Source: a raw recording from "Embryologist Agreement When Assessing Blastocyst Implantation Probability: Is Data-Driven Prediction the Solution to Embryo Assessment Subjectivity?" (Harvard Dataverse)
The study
The deposit holds 143 time-lapse recordings, each of one human IVF embryo. Its spreadsheets show that embryologists and a model graded the videos for implantation probability, and that three embryologists gave morphology scores. There are no treatment or control groups.

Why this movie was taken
It is one recording of many, collected for grading and not chosen for any event, so it may be uneventful. One living embryo sits in a round microwell of a time-lapse incubator (EmbryoScope-type, inferred). Single panel; grey is label-free transmitted light at one focal plane, with no fluorescent marker, so out-of-focus parts are hard to see. The large ring is the well wall. 564 frames, about 15 min apart, run from 0.2 h to 141.1 h on the instrument's clock (zero not stated; inferred: insemination); frame 100 = 25.0 h, 300 = 75.0 h, 500 = 125.1 h. A file check counts only about 282 distinct frames, so some neighbours may look the same. No stimulus is recorded; insemination method, culture conditions, pixel size, and this embryo's grade and outcome are not given. Compressed video, shrunk to 360 px, corner labels blanked, fixed contrast, no registration; abrupt whole-field jumps are probably instrumental.

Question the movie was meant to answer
How does this embryo's appearance change over the recording, and when?

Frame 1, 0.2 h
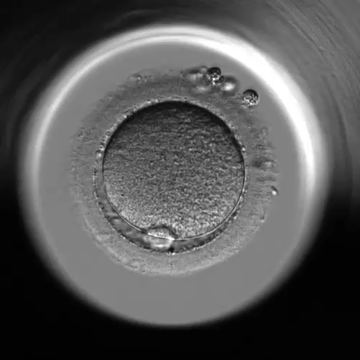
The subject is a single human egg at the very start of culture, a large cell carrying the maternal mRNA, proteins and mitochondria that normally run development until the embryo's own genome takes over, mainly around the 4- to 8-cell stage. The zona pellucida, a thick glycoprotein coat, surrounds it and will hold the early cells together; a few rounded cells stuck to its outer surface are probably leftover cumulus or corona cells. Between egg and zona lies the narrow perivitelline space, widest beside a small body that is most likely the first polar body, which would mean the egg has finished meiosis I and is arrested at metaphase II.

In other human embryos, sperm-triggered calcium oscillations release that arrest, a second polar body follows within hours, pronuclei form, and cleavage, compaction and blastocyst formation follow over five to six days. The recording asks whether and when this embryo passes these steps.

For now the egg is one intact, round cell with evenly granular cytoplasm and no visible pronuclei, as expected minutes after insemination, if the clock starts there. Fertilization cannot yet be judged: the spindle and any sperm are not resolved, and one focal plane could hide a second polar body.

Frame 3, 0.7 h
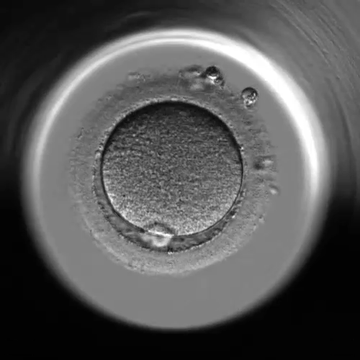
The egg is still a single cell with no visible pronuclei and no clear second polar body, so the fertilization question stays open. Half an hour is short for the spindle to finish meiosis II. In other human eggs, the second polar body usually appears a few hours after sperm entry, and pronuclei later still.

The one possible change is at the egg's surface. By 0.7 h the egg's margin beside the presumed polar body sits slightly farther from the zona, so the perivitelline space looks a little wider there, while the zona's inner edge stays put. The egg may be pulling in its cortex, losing a little water, or releasing cortical-granule contents, which in other eggs follows sperm-triggered calcium rises. A slight roll or focus shift could give the same look, so this is not evidence of activation.

One rounded cell outside the zona drops out of view by 0.5 h, probably having detached or left the focal plane.

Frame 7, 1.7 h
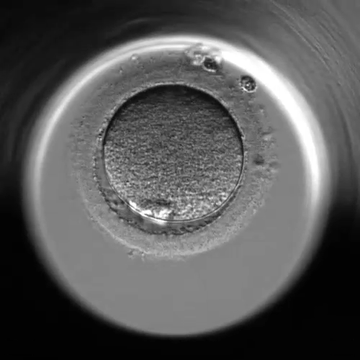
The egg is still one round cell with no visible pronuclei, and nothing here shows that meiosis II has finished. Its diameter holds steady and the perivitelline space does not widen further, so the slight widening noted at 0.7 h did not develop into sustained shrinkage.

The presumed first polar body changes position relative to the egg. Around 0.7 to 1.0 h it projects into the perivitelline space, but from 1.2 h it increasingly overlaps the egg's margin, and by 1.7 h it looks broader and irregular. The egg, zona and attached outer cells shift across the well over the same period, so the whole complex has probably rolled, bringing the polar body over or under the egg.

A second polar body, which usually forms near the first because the spindle lies close by, could also disturb this patch of cortex. No separate body or cleavage furrow is visible, so that remains a guess.

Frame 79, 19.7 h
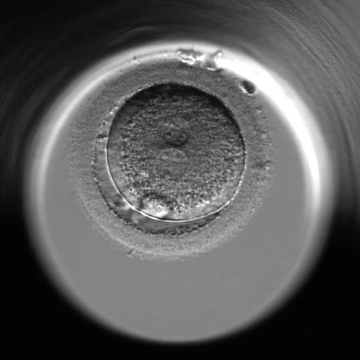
The egg has been activated and is now a zygote with two apposed pronuclei, the pattern of normal fertilization, though one focal plane could hide a third. By 2.2 to 2.5 h, within an hour of the disturbance seen at 1.7 h, a second small body stands beside the first at the cortex, and by about 5.5 h it is sharply rounded. These are probably the two polar bodies, so that disturbance was most likely meiosis II finishing rather than just rolling.

One pronucleus is faint near the centre at 10.7 h and clear by 13.7 h; its partner is faint from about 15 h and plain by 16.7 h, and they abut at 19.7 h. In other zygotes, dynein and microtubules draw them together while DNA replicates. Their nucleolar precursor bodies lie mostly toward the shared interface, where chromatin often clusters before the first mitosis.

From about 12 h granules withdraw from the cortex, leaving a clear rim. In other zygotes this halo is taken as a sign of microtubule transport carrying organelles inward (PMC8620661). Both pronuclei persist, so mitosis has not begun.

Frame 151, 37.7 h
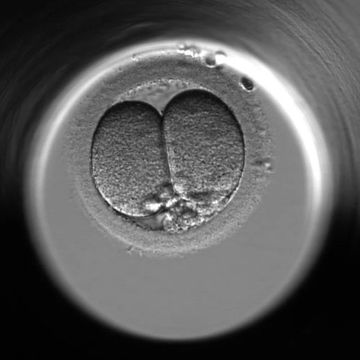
The zygote has completed its first mitosis and is now a two-cell embryo. Both pronuclei persist at 24.2 h, fade at 24.7 h and are gone by 25.2 h, so their envelopes broke down then, as happens when CDK1 activity rises. The clear cortical rim disappears as granules spread back to the cell edge, probably because mitosis reorganizes the microtubules that had held them inward.

Cytokinesis follows about two hours later. At 27.2 h the zygote abruptly shows doubled contours, as a furrow tilted to the focal plane would give, and by 28.2 h its cortex blebs on one side, probably under actomyosin contraction. By 29.7 h two overlapping blastomeres are visible. As they turn into the focal plane, one carries a large rounded lobe that shrinks from over half the egg's width at 30.7 h to about a third at 31.7 h and is gone by 32.2 h, while the blastomere beside it enlarges. Its cytoplasm was therefore probably drawn back in rather than shed. The blebs persist as fragments that gather near the polar-body site.

The blastomeres then settle into similar-sized cells pressed along a smooth interface. Granule clusters probably mark a nucleus in each from about 34 to 36.5 h; they vanish by 36.7 h, so the second mitosis has probably begun.

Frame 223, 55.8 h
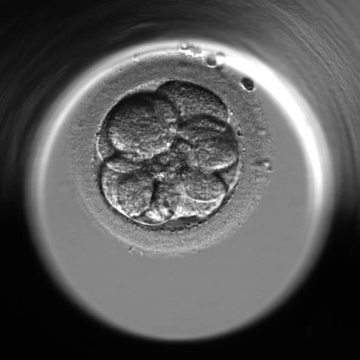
The embryo goes through its second and third rounds of cleavage, splitting the same cytoplasm into smaller cells without overall growth. Both blastomeres divide almost together: two whole cells remain at 38.5 h, both are cleft by 38.7 h, and by about 39.5 h four cells overlap in a roughly tetrahedral packing. This comes some two hours after the presumed nuclei disappeared at 36.7 h, a plausible time for mitosis.

The blastomeres then hold their arrangement through 49.8 h, a quiet stretch probably spent replicating DNA and preparing for mitosis. At 52.5 h the cells farthest from the fragment cluster divide while the other two look undivided; these follow at about 53.8 and 54.5 h, leaving about seven or eight overlapping cells by 55.8 h. This round is therefore slightly asynchronous, as is common in human embryos.

Granular fragments now lie among the blastomeres, probably displaced by the divisions. Cell outlines remain rounded and distinct, so compaction has not begun. In other human embryos, major genome activation occurs around this stage, but it cannot be seen here.

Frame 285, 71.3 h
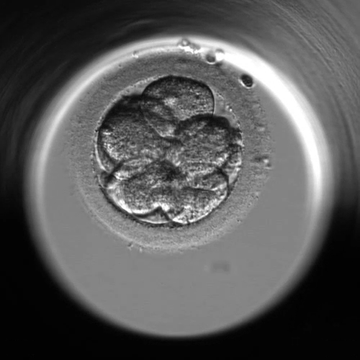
The embryo spends most of this interval in a long pause at about the eight-cell stage. By 58.3 h the ragged surface on the fragment-cluster side has smoothed into rounded blastomeres, consistent with the last division finishing. The cells then keep much the same arrangement through 66.0 h, probably while they replicate DNA and rely increasingly on embryonic transcripts.

Their contacts change slowly during the pause. The central gap narrows and several boundaries blur as neighbours press together, probably through cadherin adhesion and cortical tension. The central fragments become harder to distinguish; they could be squeezed aside, absorbed or out of focus. From 63.5 h, small irregular bodies appear beside the zona on one flank, possibly displaced fragments or blebs.

Between 66.0 and 71.3 h the blastomeres rearrange faster. One outer cell becomes narrower and rounder, opening space beside the zona, while wedge-shaped overlaps form next to it. This could be early adhesion-driven movement or the start of fourth cleavage; no new division is clear. Deep clefts remain, so compaction is at most beginning.

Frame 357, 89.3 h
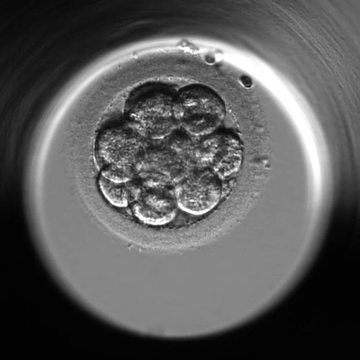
The embryo goes through its fourth round of cleavage, again dividing its cytoplasm into smaller cells inside an unchanged zona. The large blastomeres mostly rearrange until about 76 h, while small rounded bodies, probably blebs or fragments, multiply between one flank and the zona. Between 76.0 and 77.3 h the blastomeres on one side give way to smaller cells, while two broad ones opposite still look undivided. One of these splits at about 77.8 h; the other shows an internal boundary by 79.3 h and is replaced by smaller rounded cells by 83.3 h. The round therefore spreads over several hours, more asynchronously than the third, probably because the blastomeres' cell-cycle lengths have diverged.

From 83.3 h the divisions slow or stop, leaving roughly 12 to 16 cells, with overlap hiding the exact number. Their outlines are rounder and the clefts deeper than at 71.3 h, so the movements noted then were more likely a prelude to cleavage than early compaction. Cortical tension probably still outweighs cadherin-based contact spreading. In other human embryos, compaction often starts around this time, but here it is not yet visible at 89.3 h.

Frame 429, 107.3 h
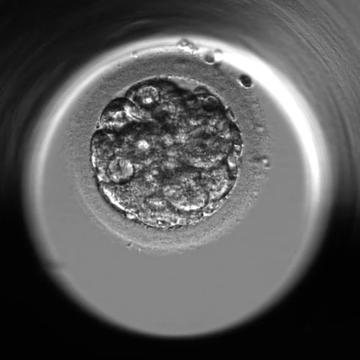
The embryo compacts into a morula, about a day after its fourth cleavage round, and fluid begins to gather in round pockets, at least one of them apparently inside a cell. Through 92.3 h the blastomeres stay round and separate. By 95.3 h boundaries in the centre blur, and between about 96.5 and 98.3 h smaller cells replace several large ones, so a fifth round of division probably overlaps with adhesion. By 101.3 h most cells form one mass with shallower clefts, probably because E-cadherin contacts spread while actomyosin tension falls there. Compaction is incomplete: rounded cells still bulge at the edge, and small bodies remain beside the zona.

A small ringed sphere shows within one outer cell at about 93 h, before compaction. It or a neighbour then enlarges, reaching about a fifth of the embryo's diameter by 100 to 101 h inside a thin rim of cell, and breaks up by 103.3 h. This is most likely a cytoplasmic vacuole. In other human embryos, vacuoles first appearing on days 3 to 4 go with lower blastocyst rates (PMC9627164). Another sphere forms on the same flank by 106.3 h, and more by 107.3 h. Some outer cells flatten against the zona by then, consistent with an early epithelium, but no single blastocoel is visible.

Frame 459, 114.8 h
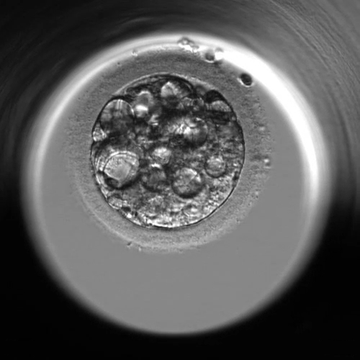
Fluid keeps gathering in many separate round pockets, probably vacuoles inside cells for the most part, rather than in one blastocoel. The clear sphere at one flank widens by roughly 60% by 114.8 h, and several along the neighbouring margin enlarge too. By 113.6 h, more spheres stand out deeper in the mass and persist. This sustained growth supports fluid over a passing focus effect. A second contour wraps the flank sphere like a thin rim of cytoplasm around a vacuole, as with the one seen around 101 h.

Na+/K+-ATPase in the outer cells may still be driving water inward, and some pockets could be gaps between cells. In mouse embryos, pressurized fluid opens many micron-sized gaps at cell contacts that coarsen into one cavity by exchanging fluid (PMC8445475). The spheres here are far larger than that, and no merging is visible.

Meanwhile the outer cells spread along the zona: by 112.3 h the notched margin opposite the largest sphere has become smooth, consistent with a sealing trophectoderm. The embryo has widened by only 1 to 2% and the zona is not clearly thinner, so it has hardly expanded, and no inner cell mass can be identified.

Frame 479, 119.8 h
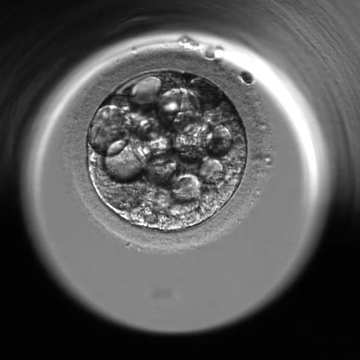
The embryo is starting to expand, so its outer cells are probably now sealed well enough to hold fluid under pressure. The outline grows about 4% in diameter, a little faster after 117.3 h, pressing closely along the zona, which looks slightly thinner. If the embryo swells evenly, that is roughly 12% more volume. Na+/K+-ATPase-driven water entry behind tight junctions would explain this.

The largest sphere hardly widens, so it cannot account for the expansion; fluid may be collecting between cells or out of focus. The spheres shift relative to one another but remain separate. Where two overlap at 119.8 h, both outlines persist, suggesting different depths rather than fusion, as vacuoles held in different cells would show. Several have textured interiors, so some may instead be rounded cells left out of compaction. Straight lines crossing the largest sphere through 119.1 h could be borders of thin cells stretched over it.

No single blastocoel or inner cell mass can yet be identified.

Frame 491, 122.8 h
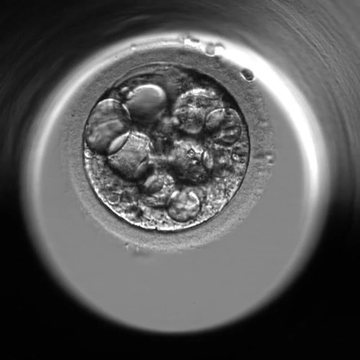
The embryo keeps expanding, so its outer cells are probably holding a seal and pumping fluid inward. The outline grows steadily by about 4 to 5% in diameter, or roughly 14% more volume if the swelling is even. The outer layer stays pressed to the zona throughout.

Inside, the spheres drift and become easier to tell apart. One near the granular margin moves outward, and a large textured one stands out by 121.8 h, though focus contributes. The smoothest sphere clearly widens over these three hours, as a fluid-filled pocket would and a rounded cell or fragment would not. The lens-shaped overlap between the two flank spheres lasts the whole time without merging. Connected cavities under pressure would be expected to coalesce, so vacuoles in neighbouring cells, or pockets at different depths, fit better. Clearer space also opens among the spheres, perhaps part of a shared, still hidden blastocoel. The textured bodies remain ambiguous and could be cells or large fragments.

No compact inner cell mass is recognisable.

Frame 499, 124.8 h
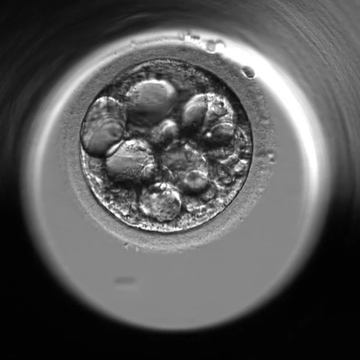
The embryo keeps swelling at about the same pace, so its outer cells are probably still sealed and drawing in water. The outline gains about 3% in diameter in two hours, roughly 10% in volume if the swelling is even. A granular cell margin also comes into view along the zona beside the smoothest sphere, probably trophectoderm.

That sphere widens by about a quarter, far more than the embryo. A small vesicle on its shoulder dwindles and is not visible from 124.1 h, so it may have fused or left focus. This growth again suits a fluid-filled vacuole or cavity.

The textured spheres behave more like loose bodies: two near the granular margin overlap from 123.6 h, then separate, with one looking larger by 124.8 h. The flank pair's overlap narrows, perhaps as swelling draws them apart. A single blastocoel and a compact inner cell mass remain unidentifiable.

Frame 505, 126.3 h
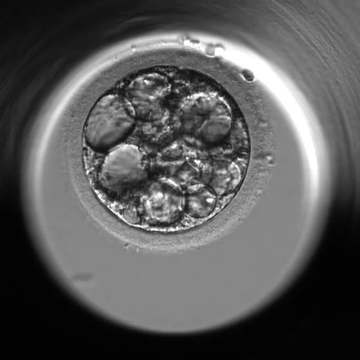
The embryo has partly collapsed, probably because its outer layer leaked pressurized fluid. Its diameter creeps up by about 1% through 125.6 h, then drops by about 4% by 125.8 to 126.3 h, roughly 11% of its volume if shrinkage is even. By the common clinical rule, a loss under 50% counts as a contraction and not a full collapse (PMC6993169). In the same 15-minute step the smoothest sphere disappears, leaving smaller textured bodies in its place, and the adjoining margin pulls inward and becomes notched.

That sudden loss supports a fluid-filled sphere, but it held only about 2 to 3% of the embryo's volume, so fluid probably left a wider, connected space too. A brief tight-junction failure or a contracting outer cell could open the leak; neither is resolved. A focus change alone would not explain the smaller outline.

The flank pair separates during the collapse, yet both bodies persist, as do the textured ones, so they are probably sealed off from the leak, as vacuoles, whole cells or fragments would be. No re-expansion is clear by 126.3 h.

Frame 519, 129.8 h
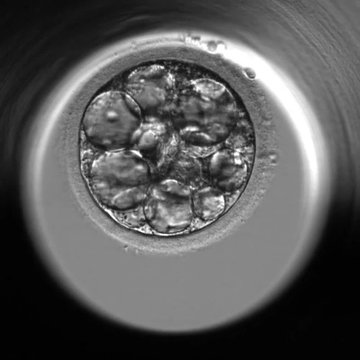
The embryo re-expands after its partial collapse, so its outer layer has probably resealed while Na+/K+-ATPase keeps drawing in water. Its diameter climbs gradually by about 6% over 3.5 h, nearly a fifth in volume if even, which regains all the lost size and slightly more. The slow refilling contrasts with the 15-minute loss, as expected when a leak outpaces pumping. The margin notched by the collapse is smooth again, pressed against the zona.

The spheres swell too. The lower member of the flank pair widens by about a quarter. In the group opposite, two overlapping outlines at 126.3 h give way to one large sphere by about 127.6 h, by fusion or a change in depth. Cells or fragments would not normally enlarge this way within hours, so fluid-filled vacuoles or walled-off cavities fit better, even for some of the textured bodies. The flank pair meets again without merging.

Granular material is squeezed between them, but no single blastocoel or compact inner cell mass is recognisable.

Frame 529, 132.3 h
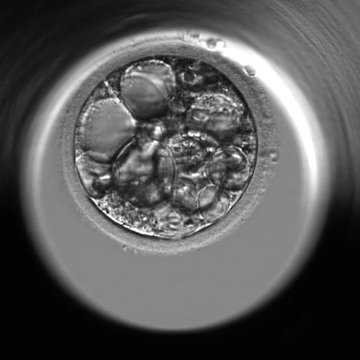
The embryo keeps expanding without another collapse, so its outer layer is probably sealed and still taking in water. Its diameter rises steadily by about 3% (roughly 10% in volume if even), and the zona looks slightly thinner.

Inside, the compartments rearrange faster than the outline grows. Between 130.6 and 131.1 h the bottom sphere is lost from view. A large textured body now lies beside its place and shifts toward the centre by 132.3 h, probably the lower flank sphere, though fusion or a depth change is possible. The two no longer clearly separate, and granular cells become prominent along the zona there, probably trophectoderm.

The upper flank sphere becomes smooth and angular by 130.6 h. From 131.6 h a taut, straight strand runs from its corner to the margin beside its neighbour. Rounded cells rarely take this form; fluid compartments sharing stretched cell walls would, strengthening the fluid-compartment reading for this pair. The textured bodies remain ambiguous, and no single blastocoel or compact inner cell mass is identifiable.

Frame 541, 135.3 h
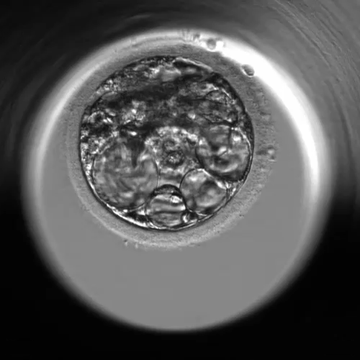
The embryo's walled-off fluid spaces open into a larger cavity, and then the embryo partly collapses a second time. The wall and taut strand between the two flank spheres are last clear at about 133.1 h. By 133.3 h the smooth sphere has lost its closed outline, and by 133.6 h its neighbour is gone too, leaving irregular clear space against a granular sheet along the zona, probably trophectoderm. The embryo still widens by about 3% through 134.6 h, so the fluid probably stayed inside as shared cavity, although turning or a focus change could contribute. This supports the fluid-compartment reading and is the best blastocoel candidate so far.

The outline then shrinks by about 8% by 135.3 h, roughly a fifth of the volume if even, as the clear space closes and the zona looks thicker. A junctional leak or contraction could drain it. The large textured bodies persist, so they are probably cells, fragments or vacuoles sealed off from that leak. A rounded granular central mass becomes clearer, but calling it inner cell mass would be a guess.

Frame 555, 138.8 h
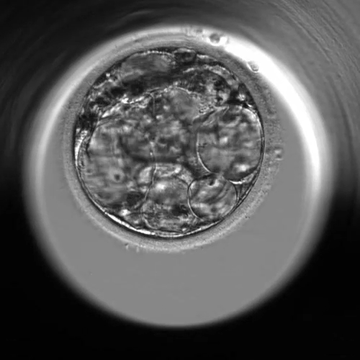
The embryo refills after its second collapse, so its outer layer has probably resealed and resumed pumping. Its diameter stays nearly flat until 136.6 h, then climbs about 8 to 9% by 138.8 h, over a quarter more volume if even, which restores or slightly exceeds the pre-collapse size. The zona thins again as the outer cells press against it.

Interior compartments remodel during the pause, before most of the swelling. The spheres on one flank overlap at 135.8 h, become angular at 136.6 h, and by 137.1 h one large and one smaller sphere remain, through fusion or displacement. The large one then stays round, about a quarter wider than at 135.3 h, which favours a fluid compartment over a fragment.

A thin beaded strand, perhaps a stretched cell border or process, lengthens from 136.6 h. The central granular mass loses its outline by 137.6 h, weakening its inner cell mass candidacy. By 138.8 h a broad compartment lies beneath an arched granular layer; it may be the blastocoel, but its textured interior leaves that uncertain.

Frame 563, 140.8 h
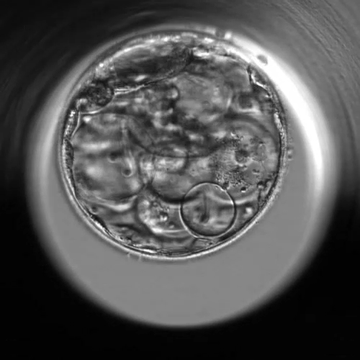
The embryo undergoes its fastest expansion yet and now resembles an expanded blastocyst, so its outer epithelium is probably well sealed and taking in water rapidly. Its diameter rises by roughly 15% in two hours, about half more volume if even, and most of this comes within an hour from about 139.3 h. The zona stretches to a thin shell, its outer edge now moving outward too, but shows no breach, so hatching has not begun.

Fluid spaces seem to open into one another meanwhile. A second large compartment emerges beside the big flank sphere by 140.1 h; by 140.6 h the wall between them and the sphere's closed outline are lost, with no collapse. Fusion fits, though focus may contribute. The smaller sphere stays sharply round and widens only about 13%, probably a still-sealed vacuole or cavity.

The cells along the zona flatten, and a granular patch at 140.8 h may be a trophectoderm cell seen face-on. The arched layer narrows to a lens-shaped mass against the zona, a possible inner cell mass, but its cells are unresolved.

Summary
A human embryo divides a fixed cytoplasm into smaller cells, joins them by adhesion, then forms an outer epithelium that pumps fluid inward. Here a probable second polar body appeared by about 2.5 h, and the egg became a zygote with two apposed pronuclei by 19.7 h; these disappeared between 24.2 and 25.2 h. The first cell division began at about 27.2 h and gave two blastomeres, which divided into four at about 38.7 h and seven or eight by 55.8 h. After a long pause, an uneven fourth round (about 76 to 83 h) gave roughly 12 to 16 cells. Adhesion then probably outweighed cortical tension, and the cells compacted incompletely by about 101 h.

Round fluid pockets, at least some probably vacuoles inside cells, appeared from about 93 h and enlarged by 114.8 h. The embryo swelled slowly from about 113 h and faster from 117 h, probably through Na+/K+-ATPase-driven water entry behind tight junctions. It partly collapsed at about 125.8 and 135 h and refilled each time. After 138.8 h it expanded fastest, stretching the zona to a thin shell by 140.8 h, with no hatching seen.

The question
The movie answers the question clearly for the main sequence and partly for the details. The embryo changes from a single egg (0.2 h) to a two-pronuclear zygote (19.7 h), a two-cell embryo (about 30 h), four cells (about 39 h), about eight cells (55.8 h), a partly compacted morula (about 101 h), a many-chambered, swelling embryo (114.8 to 129.8 h) and what resembles an expanded blastocyst (140.8 h). One focal plane leaves exact cell numbers, the start of a true blastocoel and the inner cell mass unresolved. Implantation potential cannot be judged.

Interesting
1. Fluid gathers in many round compartments rather than one obvious blastocoel, whereas two other embryos of this set show one broad cavity by about 103 to 111 h. A ringed sphere inside a cell at 93 h, and a thin rim around later ones, point to vacuoles. Walls between some disappear (133.1 to 133.6 h, 140.1 to 140.6 h), yet one sphere stays sealed at 140.8 h, so separate cavities may be present too. Confidence is moderate; membrane dye with three-dimensional imaging, or multi-plane recordings, would separate them.

2. Shrinkage is faster than refilling: most of the first loss takes 15 minutes, the second about 45 minutes, recovery hours. The losses, about 11% and 21% of volume if even, are contractions by the usual 50% rule (PMC6993169). Junctions may fail briefly, perhaps when a cell divides or contracts. The volume loss is fairly certain, its cause a guess. Fluorescent dextran in the medium, with live junction and chromosome markers, could test this.

3. The fastest swelling (roughly 15% in diameter, mostly 139.3 to 140.3 h) follows the second recovery and accompanies compartment opening. Better sealing, stronger pumping or a softer zona could explain it. The timing is clear, the link uncertain. Ouabain, junction imaging and zona stiffness measurements, in donated research or animal embryos, could distinguish these.

